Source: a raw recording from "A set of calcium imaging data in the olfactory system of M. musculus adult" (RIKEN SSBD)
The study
In vivo two-photon GCaMP imaging of sensory neuron cell bodies, their axon terminals in olfactory bulb glomeruli, and mitral/tufted cells, comparing activity during nasal airflow and during odors at several dilutions.

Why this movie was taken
One recording of many, in a series pairing continuous with periodic airflow (one artificial sniff per 0.6 s). This is the continuous one, with valeraldehyde 1:10000; odor, dilution and airflow are inferred from file labels. It shows olfactory bulb mitral/tufted cells, thought to be dendrites in glomeruli. GCaMP (variant not recorded) brightens when calcium rises. Both panels show the same 509 x 24 µm strip. Top: gray fluorescence, lightly smoothed. Bottom: dF/F against the mean of 41-46 s, blurred 4 µm: black no change, red +30%, yellow +80%, white +150% or more, blue -25%, cyan -50%. The 188 frames, 0.106 s apart, each average 3 scans and cover 41.0-60.8 s of a 315 s recording. Stimulus times are not recorded; the first of six presentations is inferred at about 48 s, and the odor may be pulsed. No motion or bleaching correction; detector offset not subtracted. The recording was not chosen for what it shows.

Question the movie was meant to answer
Does fluorescence change around odor presentation under continuous airflow, and if so where, when and in which direction?

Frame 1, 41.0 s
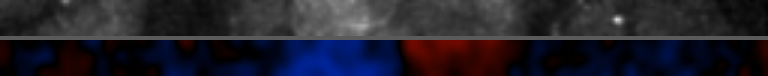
Mitral and tufted cells, the output neurons of the olfactory bulb, each send an apical dendrite into a single glomerulus, where sensory axons carrying one type of odorant receptor release glutamate onto them. Periglomerular and short-axon cells inhibit those axons and dendrites, so an odor can raise activity in one glomerulus and lower it in another. In other studies, many mouse sensory neurons also respond to the pressure of airflow, so steady flow could itself drive the bulb. The recording asks what valeraldehyde adds to, or takes from, that background when no sniff rhythm patterns the input.

About 7 s before the inferred odor, the dendrites are already active unevenly. Rounded patches of GCaMP-labelled neuropil separated by dimmer gaps are probably glomeruli crossed by this thin strip. The brightest, near the middle, sits roughly an eighth below its own 41–46 s mean, while its immediate neighbour is modestly above its mean, and the change of sign falls at a sharp border. Most other tissue lies near baseline. Opposite signs side by side argue against a uniform shift in brightness and suggest separate ongoing fluctuations, from spontaneous, breathing-related or airflow-driven input. One frame cannot show whether one glomerulus inhibits the other.

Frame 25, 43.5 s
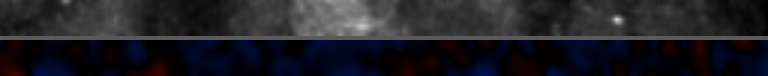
The dendrites in the brightest glomerulus fire a spontaneous burst well before the inferred odor. Their calcium comes up to the mean for an instant at 41.2–41.3 s, stays below it, mostly 15–20% low, from 41.5 to 42.3 s, then jumps to about 20–25% above by 42.6 s. It drops about 10% below by 42.9 s, wobbles up to 7% above at 43.3 s and is just under the mean by 43.5 s. The rise fills this one patch and stops at its borders, so it is too large and too local for noise or a shift of the whole field. Mitral and tufted dendrites in one glomerulus share sensory input and are coupled by chemical mechanisms and by connexin-36 gap junctions in other work [PMC12637039], which probably explains why they rise together. The fall probably combines calcium clearance with GCaMP's own slow decay.

The neighbour is about 8–10% above its mean at 41.2 s, when the bright glomerulus has also just risen, so a simple seesaw of mutual inhibition does not fit. Whether breathing, airflow or intrinsic bursting drives this is unclear, but any odor response must stand out from swings this large.

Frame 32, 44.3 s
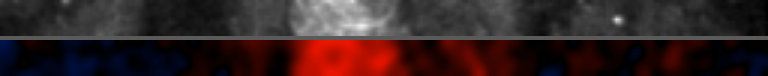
The dendrites in the brightest glomerulus fire again, still more than 3 s before the inferred odor. Their calcium sits about 5% below the mean at 44.0–44.1 s, passes it at 44.2 s and reaches 25–30% above by 44.3 s, filling the patch to its borders. A smaller, brief rise of about 10% across the same patch at 43.8 s came between the large ones, so activity recurs but varies in size. Repeated breath- or airflow-linked input, amplified to different degrees within the glomerulus, could produce this, as could intrinsic bursting; no breathing record is available to tell them apart.

The neighbour rises only weakly, by just under 10%, and overlaps the large burst, which again speaks against a strict seesaw and allows some shared drive. At 44.2 s a faint rise also spans more distant tissue, but it mostly fades as the bright glomerulus climbs. A small focus shift might explain that faint, broad change, but hardly the strong rise confined to one glomerulus.

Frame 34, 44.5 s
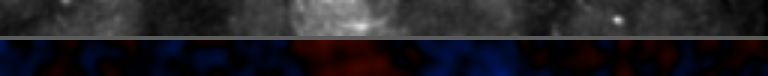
The burst in the brightest glomerulus ends almost as soon as it peaks: dendritic calcium falls from 25–30% above the mean at 44.3 s to about 16% at 44.4 s and 4% at 44.5 s, across the whole patch together. The dendrites have probably stopped firing in concert, leaving calcium to be pumped out and GCaMP to release it. Because the 41–46 s mean includes the bursts, their quiet level lies below it, so this fall is only part of the way down. Ordinary clearance could explain its speed without active inhibition.

The neighbouring glomerulus goes from just under 10% above its mean to about 4% below, crossing near 44.4 s while the bright one is still elevated. Delayed inhibition through periglomerular or short-axon cells could do this, but so could the end of a brief shared input. The dip is tiny, within the spread of resting fluctuations, so it is weak evidence for inhibition.

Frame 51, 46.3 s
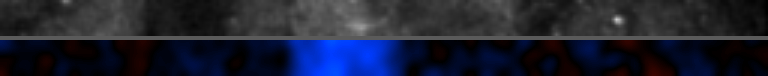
The dendrites in the brightest glomerulus keep switching between active and quiet, still before the inferred odor. The decline noted at 44.5 s did not run on to the quiet level: calcium climbs again to about 16% above the mean at 44.6–44.7 s, dips just below it at 44.9 s and reaches about 10% above at 45.1 s, so firing came in several bouts. Calcium then drops to 15–17% below the mean by 45.3–45.4 s, recovers to roughly 14% above at 45.8 s, and sinks through the mean at 46.0 s to about a fifth below at 46.3 s.

This low is about as deep as the one at 42.0 s, so it probably marks the glomerulus's usual low state between bursts rather than active suppression. Calcium clearance after input pauses could explain falls this fast only if the GCaMP variant is quick. The neighbour shows no matching rise at either low, further weakening a seesaw, and the drops stop at the glomerular border, which argues against a focus shift. The peaks from 44.3 s on are 0.4–0.6 s apart, which would suit a roughly twice-per-second drive such as breathing, but they vary in size and are too few to establish a rhythm.

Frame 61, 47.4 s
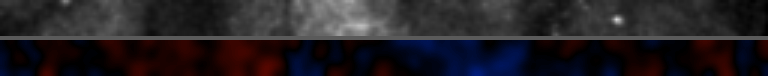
The dendrites in the brightest glomerulus stay quiet for most of a second and then become active again. Their calcium climbs partway from about a quarter below the mean at 46.3 s, then stays roughly 13–20% below it through 47.1 s before returning to the mean across the patch by 47.4 s. This sustained low supports a resting level between bursts, though its wobble suggests that some weak input persists. The late recovery resembles earlier ones and comes before the inferred 48 s odor, so it is probably ongoing activity; the uncertain stimulus time prevents a firmer claim.

Dendrites on one side brighten by about 10–15% at 46.5–46.6 s and fade by 46.8 s, when those on the other side rise briefly and weakly. Glomeruli may therefore receive differently timed inputs, although changes this small and broad could include slight focus shifts. Both sides fade while the bright glomerulus remains low, again unlike a strict seesaw.

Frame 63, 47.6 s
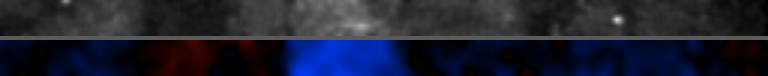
The dendrites in the brightest glomerulus fall quiet again: the recovery at 47.4 s was a brief return to the mean that never grew into a burst. Their calcium slips to roughly 5–10% below the mean at 47.5 s, then to about a fifth below by 47.6 s, filling the patch and stopping at its borders. Firing has probably lapsed, leaving calcium to clear. The depth and speed match the drops ending at 45.4 and 46.3 s, so neither inhibition nor odor is needed to explain it, although an odor arriving earlier than the inferred 48 s cannot be excluded.

Dendrites on one side were already about 5–10% above the mean and weaken as the bright glomerulus falls, which gives no sign of release from its inhibition. Those on the other side move from about 5% below to nearer the mean, an opposite change too small to show that the two are coupled.

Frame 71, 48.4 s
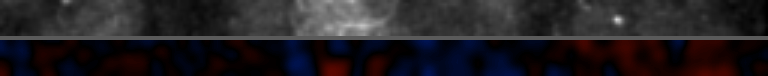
The dendrites in the brightest glomerulus stay quiet for about half a second, then become active around the inferred odor onset. Their calcium remains about 20% below the mean until 48.0 s, bottoms near 25% below at 48.1 s, rises to roughly 13% below by 48.3 s and reaches the mean by 48.4 s. A few fine processes, probably dendritic branches, brighten most, while one margin still lags.

Renewed excitatory input probably drives this, but its source is open: valeraldehyde could have arrived, or another spontaneous burst could be starting. The timing suits odor; the starting level, speed and size match the recovery at 42.3–42.7 s, so far without exceeding it.

On one side, dendrites in a more distant patch peak only about 5–10% above the mean at 48.0–48.1 s and fade as the bright glomerulus recovers. Distant tissue on the other side rises by 3–4%. Reciprocal inhibition could fit the first and shared input the second, but both changes are within earlier fluctuations.

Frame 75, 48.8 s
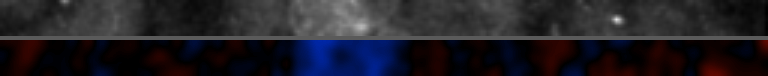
The brightest glomerulus drops back without a burst, so valeraldehyde has evoked no clear excitation there by 0.8 s after the inferred onset. Its GCaMP signal holds near the mean through 48.5 s, falls to roughly 14% below by 48.6 s, and stays about 10% below through 48.8 s. This is shallower than the pre-odor lows, so odor-driven inhibition is possible but not needed.

Most of the fall takes about 0.1 s, which is fast for calcium clearance plus GCaMP decay unless the dendrites' truly silent level lies deeper than any low seen so far, with some firing continuing in the lows. The thin bright process and curved rim seen at 48.4–48.5 s fade with it, probably because those branches had been the most active. A slight focus change is a weaker alternative: bright structures elsewhere keep their places and surrounding tissue barely changes.

As it falls, adjoining tissue recovers from about 4% below to the mean. Release from inhibition could do this, but the change is within resting fluctuations. Farther along that side, a weak rise of about 5% fades by 48.7 s.

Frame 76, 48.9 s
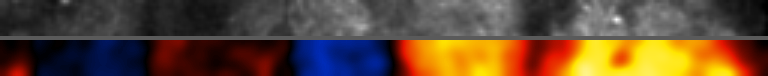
Valeraldehyde has probably now reached the receptors, and mitral and tufted dendrites in two glomerular territories on one side of the brightest glomerulus become strongly active together. Between 48.8 and 48.9 s their GCaMP signal jumps from near the mean to roughly 60–70% above it in the adjoining territory and about 80–90% in the core of the farther one, at least twice any earlier burst. Such a fast, simultaneous rise fits a synchronous volley from odor-sensitive axons, probably amplified within each glomerulus. A compact bright spot in the farther territory stays in place and brightens proportionally less, so movement alone is a poor explanation. The dim gap between them rises less, perhaps through stray light or sparse dendrites.

The brightest glomerulus remains only about 13–15% below its mean, within its established range, so it shows neither excitation nor demonstrable new inhibition. The dim tissue just beyond it rises by about 8% and the outermost tissue slips by about 4%, neither yet outside earlier fluctuations. The 48.4 s recovery therefore now looks more like ongoing activity than odor arrival.

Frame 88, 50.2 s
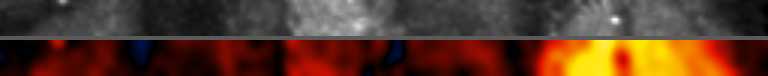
The dendrites in the two odor-responding territories reach their strongest activity yet, then fire a second volley. Their GCaMP signal peaks near 49.2 s, at roughly 110% above the mean in the adjoining territory and well over 150% in the farther one, sags by 49.5–49.7 s, and climbs again at 49.8–49.9 s. The roughly 0.6 s spacing suggests pulsed valeraldehyde, although breathing could also pattern the input. The second peak is about half the first in the adjoining territory but nearly as large as it in the farther one, so receptor adaptation or inhibition seems to act glomerulus by glomerulus. By 50.2 s the adjoining territory is about 10% above its mean while the core of the farther one remains 65–80% above, probably because its excitation is stronger or longer-lasting.

Dim tissue beyond the middle glomerulus, until now the brightest, rises about 25% and then slightly more at the two peaks, so it too is excited, more weakly. The outermost tissue instead dips about 13% at 49.1–49.3 s, three times deeper than any earlier low there, and recovers by 49.5 s: a real decrease, from lateral inhibition, reduced sensory drive or tissue movement. The tissue does slide about 1.6 µm sideways between 49.1 and 49.9 s and stays displaced; that alone would slightly raise the outermost signal and is far too little to make the volleys.

The middle glomerulus stays mostly low, then reaches 10–15% above its mean by 50.0–50.2 s as the responders fade. Release from inhibition could explain this, but so could its ongoing fluctuations.

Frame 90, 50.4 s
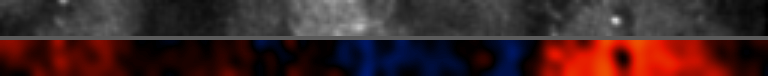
The mitral and tufted dendrites in the farther odor-responding territory are winding down from the second volley. Their GCaMP signal in its core falls from 65–80% above the mean to roughly 45% at 50.3 s and 30% at 50.4 s, across the whole territory. This smooth decline suggests that excitation has faded and calcium is clearing. Another volley at the earlier 0.6 s spacing would be due about now, but none has begun, so the odor pulses may have ended, or two peaks were too few to establish a rhythm.

The adjoining territory slips from about 10% above its mean to within a few percent of it, an ordinary return to rest. The outermost tissue, which dipped at the first volley, now stands about 10–12% above its mean, perhaps a rebound, though only slightly beyond its resting range.

The middle glomerulus reaches about 20% above its mean at 50.3 s, then drops to near it within one frame. Falling while the responders also decline weakens release from inhibition as an explanation for its rise; ongoing activity fits better.

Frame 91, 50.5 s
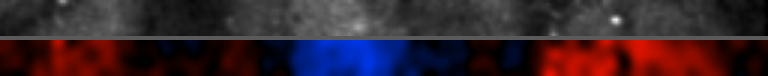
The dendrites in the middle glomerulus finish switching off. Their GCaMP signal goes from about 20% above the mean at 50.3 s to near it at 50.4 s and 16–20% below it now, across the whole patch. This is within the range of lows reached before odor, so a pause in ongoing excitation explains it without requiring inhibition by the responding glomeruli. The farther territory's signal is meanwhile losing about a third of its excess every 0.1 s. Clearance at that pace could produce the middle glomerulus's fall too, provided its truly silent level lies near 40% below the mean, well under its usual lows; those lows would then still contain some firing. The whole strip remains about 1.6 µm to one side of where it began, but it does not jump during this fall, so sideways movement is not the cause.

The farther territory keeps winding down, from roughly 30% to about 20% above the mean. A third volley is now overdue at the 0.6 s spacing, which further weakens the idea of continuing pulsed drive. The adjoining territory stays within a few percent of its mean, too flat to show coupling. The outermost dendrites beyond the middle glomerulus stay about 11% above theirs, possibly a weak late rebound.

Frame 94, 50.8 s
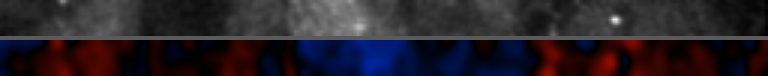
The dendrites in the farther odor-responding territory come close to rest, ending the clear response about 2 s after it began. Their GCaMP signal slides from roughly 20% above the mean to about 5%, with no third volley. Since 50.1 s the excess has halved about every 0.17 s, which fits calcium clearance and GCaMP decay once sensory drive stops, although waning input could also shape it.

The middle glomerulus stays near its usual low, about a fifth below the mean, through 50.7 s, then recovers within one frame to roughly 5% below. The side containing its bright spot reaches only about 12% below, partly because the tissue has moved about 1.6 µm and a dimmer spot now lies where the bright one was. Renewed ongoing input probably explains the recovery, as before. The adjoining territory remains slightly below its mean, while the outermost tissue beyond the middle glomerulus weakens to about 6% above.

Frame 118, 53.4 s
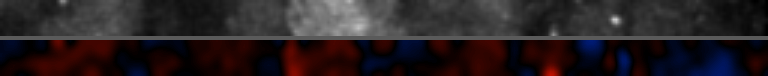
The odor-responding dendrites stay quiet for more than 2 s, while the middle glomerulus resumes its irregular swings. The farther territory hovers within about 5% of its mean, and part of it dips slightly below by 53.4 s. The adjoining territory recovers from slightly low to near its mean. No third volley of the earlier size appears, so valeraldehyde drive has probably ended or the receptors have adapted.

Paired brighter and dimmer edges persist beside the compact spot because the tissue has remained about 1.6 µm to one side of its 41–46 s position since the response. So small an offset cannot explain the volleys, but it does hold the middle glomerulus's bright-spot side some 6% too low.

The middle glomerulus is 10–15% low from 51.5 to 51.7 s, rises about 10% above its mean at 51.9 s, is low again at 52.3–52.5 s, touches the mean at 52.7 s, sinks to 11% below at 53.0 s and is 5–10% above by 53.4 s. Neighbouring tissue opposite the responders brightens by roughly 10–15% at 53.0 s and fades as it recovers. Reciprocal inhibition could explain that single exchange, but so could separately timed ongoing input.

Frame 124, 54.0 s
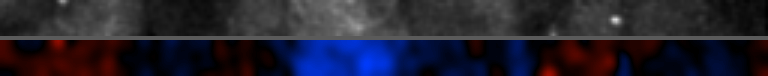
The dendrites in the middle glomerulus switch off again, this time gradually. Their GCaMP signal holds about 10% above the mean through 53.5 s, nears it by 53.7 s and reaches about 17–20% below by 54.0 s, slightly deeper around the bright spot. Ongoing excitation has probably lapsed, letting calcium clear. A decline spread over half a second is slower than the abrupt earlier drops, as if firing tapered off rather than stopped at once, and the dendritic strands stay recognizable, so a large focus shift is unlikely. The depth matches the pre-odor lows, so inhibition is not required.

The bright-spot side falls below its mean first and remains lowest, as expected if the persistent small displacement of the tissue biases it downward.

The farther odor-responding territory stays within about 5% of its mean and the adjoining one slightly below, so no volley returns. The outermost tissue brightens briefly at 53.9 s, too weakly and patchily to show coupling.

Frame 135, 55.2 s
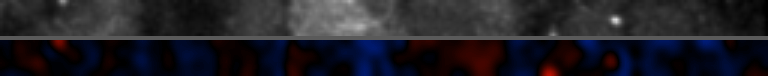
The dendrites in the middle glomerulus keep fluctuating, now weakly and without a full burst. From about 17–20% below the mean, their GCaMP signal eases to roughly 12–15% below at 54.2–54.4 s, rises to about 7% above at 54.7 s, sinks to 11% below by 55.0 s and nears the mean again by 55.2 s. Small, intermittent ongoing input probably drives this. The two recoveries are about 0.5 s apart, but two are too few to show a rhythm, given the irregular earlier swings. The bright-spot side stays lowest throughout, as the tissue's small displacement would predict.

Parts of the outermost tissue opposite the responders are just under 10% above their mean at 54.0 and 55.0 s, when the middle glomerulus is low, but not at 54.4 s, so lateral inhibition is not shown. The farther odor-responding territory stays near its mean. The adjoining one ends about 3–5% above, far below its valeraldehyde response and within spontaneous fluctuations.

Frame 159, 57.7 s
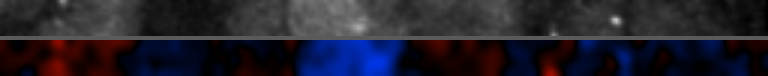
The dendrites in the middle glomerulus fire two more bursts, about 7.5 and 8.5 s after the inferred odor onset, then return to their quiet state. Their GCaMP signal jumps from 10% below the mean at 55.3 s to about 17% above at 55.5 s and is back at the mean 0.1 s later. After a low near 10% below at 56.1 s it stands about 16–23% above from 56.4 to 56.7 s, falls to 7% below by 56.9 s and, after small wobbles, sinks to about 13% below by 57.7 s. The peaks resemble those before odor, so valeraldehyde has not lastingly silenced this glomerulus or visibly strengthened its ongoing activity. Both rises end at the glomerular border while the rest of the strip barely changes, which favours real calcium rises, though a slight focus change is not excluded.

The farther responding territory is at most about 8% above its mean during the larger burst, and the adjoining one shows no volley. Adjoining tissue is about 5% low as that burst ends, so release from inhibition is not evident. Parts of the outermost tissue opposite rise about 10% at 57.7 s, within earlier fluctuations.

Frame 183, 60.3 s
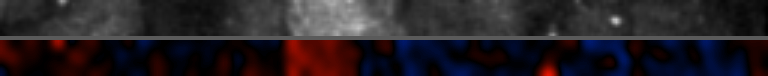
The dendrites in the middle glomerulus keep switching between quiet and active, 10–12 s after the inferred odor onset, and fire one more clear burst. From about 20–25% below the mean at 57.8 s, their GCaMP signal reaches it at 58.0–58.2 s, sinks to about 15% below by 58.4 s, rises 8% above at 58.7 s and falls to 11% below by 59.0 s. It then peaks about 20% above at 59.5 s, dips to 9% below at 60.0 s and stands roughly 10% above by 60.3 s. Intermittent ongoing input probably drives this. The bright-spot side stays lower throughout, because of the small displacement.

The outermost tissue opposite the responders brightens together with the 59.5 s burst, by about 13%, and the adjoining territory rises about 9% just after it, so reciprocal inhibition is not supported and some shared drive is possible.

The farther responding territory sits about 5% below its mean from 59.0 s and shows no volley. Valeraldehyde's clear effect therefore remains the brief response from 48.9 to about 50.8 s.

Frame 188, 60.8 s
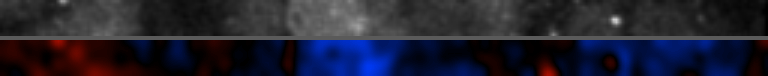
The dendrites in the middle glomerulus complete one more cycle and switch off. Their GCaMP signal eases from roughly 10% above the mean at 60.3 s to near it by 60.5 s, then reaches 13–15% below by 60.7 s and stays there at the end. The bright-spot side lies lowest, as before. Fading ongoing input followed by calcium clearance probably explains this graded fall.

Tissue opposite the responders brightens by about 5–10% at 60.5–60.6 s, as the glomerulus falls, but its nearer part fades while the glomerulus remains low, so sustained release from inhibition is not supported. The adjoining responding territory rises only briefly and weakly; the farther one stays slightly below its mean.

Overall, the strip shows one strong, brief excitation of two glomerular territories and a weaker one in dim tissue beyond the middle glomerulus, probably by valeraldehyde, with a short dip in the outermost tissue at the first volley. The middle glomerulus fluctuates before and after, with no demonstrable odor-driven inhibition; this stretch contains one presentation.

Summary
Mitral and tufted cells collect odorant-receptor input through dendrites in individual glomeruli, where sensory axons excite them and local interneurons can restrain them. Under continuous airflow the system was already active. The middle glomerulus switched irregularly between lows about 15–25% below its 41–46 s mean and bursts 20–25% above it (42.6, 44.3 s), while other tissue changed by less than 10%. At 48.9 s, probably as valeraldehyde reached the receptors, dendrites in two territories on one side brightened together. They peaked near 49.2 s at about 110% in the adjoining territory and well over 150% in the farther one, then rose again at 49.8–49.9 s. Dim tissue beyond the middle glomerulus rose about 25% near both peaks, while the outermost tissue dipped about 13% at the first. The adjoining territory was nearly at baseline by 50.2 s; the farther one, its excess halving every 0.17 s, approached rest by 50.8 s. The tissue slid about 1.6 µm sideways during the response and stayed there, too little to explain it. The middle glomerulus kept its own swings, with bursts at 55.5, 56.5 and 59.5 s, and ended low at 60.8 s.

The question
The movie answers largely. Fluorescence clearly rises around the inferred odor time, strongly in two neighbouring territories and weakly in dim tissue across the middle glomerulus, from 48.9 to about 50.8 s, with peaks near 49.2 and 49.8 s. The strong rise is far larger than any pre-odor swing and does not recur by 60.8 s. A decrease also appears: the outermost tissue falls about 13% at 49.1–49.3 s, against a pre-odor minimum of 4% below. Its cause is open, because tissue was moving then. The middle glomerulus shows no odor-linked decrease; it was as low at 46.3 and 48.1 s as after odor. In a companion recording under periodic airflow, apparently of the same glomeruli, the same territories rise within one frame of the same time, again with two peaks, and the outermost tissue dips by about 12%, which strengthens the case for odor. There the farther territory also oscillates every 0.6 s before odor, with the outermost tissue in antiphase; under continuous airflow that rhythm is absent. Stimulus time is still inferred, and neither recording has an odor-free trial.

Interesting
1. The middle glomerulus bursts on its own under steady airflow, and in the companion its swings do not follow the 0.6 s airflow either. Airflow-sensitive axons therefore look less likely than breathing, intrinsic bursting or central input; in rats, much spontaneous bulb activity survives block of the olfactory nerve [PMC3166066]. Its fastest falls match the clearance rate seen in the farther responder if its silent level lies near 40% below the mean, so its lows may still contain firing. I am fairly sure of the fluctuations; their source is unknown. Record respiration, stop the airflow, block glutamate receptors, and image a calcium-insensitive marker alongside.

2. The responders show two peaks about 0.6 s apart, then no third; the second is halved in the adjoining territory but almost undiminished in the farther one. Two peaks under both airflows suggest that odor delivery sets the spacing, with breathing still possible; adaptation or presynaptic inhibition could shrink the second peak glomerulus by glomerulus. I am confident of the peaks, not the mechanism. Log odor delivery with a photoionization detector, image the axon terminals, and block GABA-B receptors.

3. The outermost tissue dips while its neighbours are excited. Lateral inhibition could do this, but in other work suppressed mitral/tufted calcium usually accompanied reduced glutamate input [PMC8059884], and a tilt of the moving tissue remains possible. Confidence in the dip is fair, in its cause low. Compare all six presentations with odor-free trials after motion correction, and image glutamate on the same dendrites.

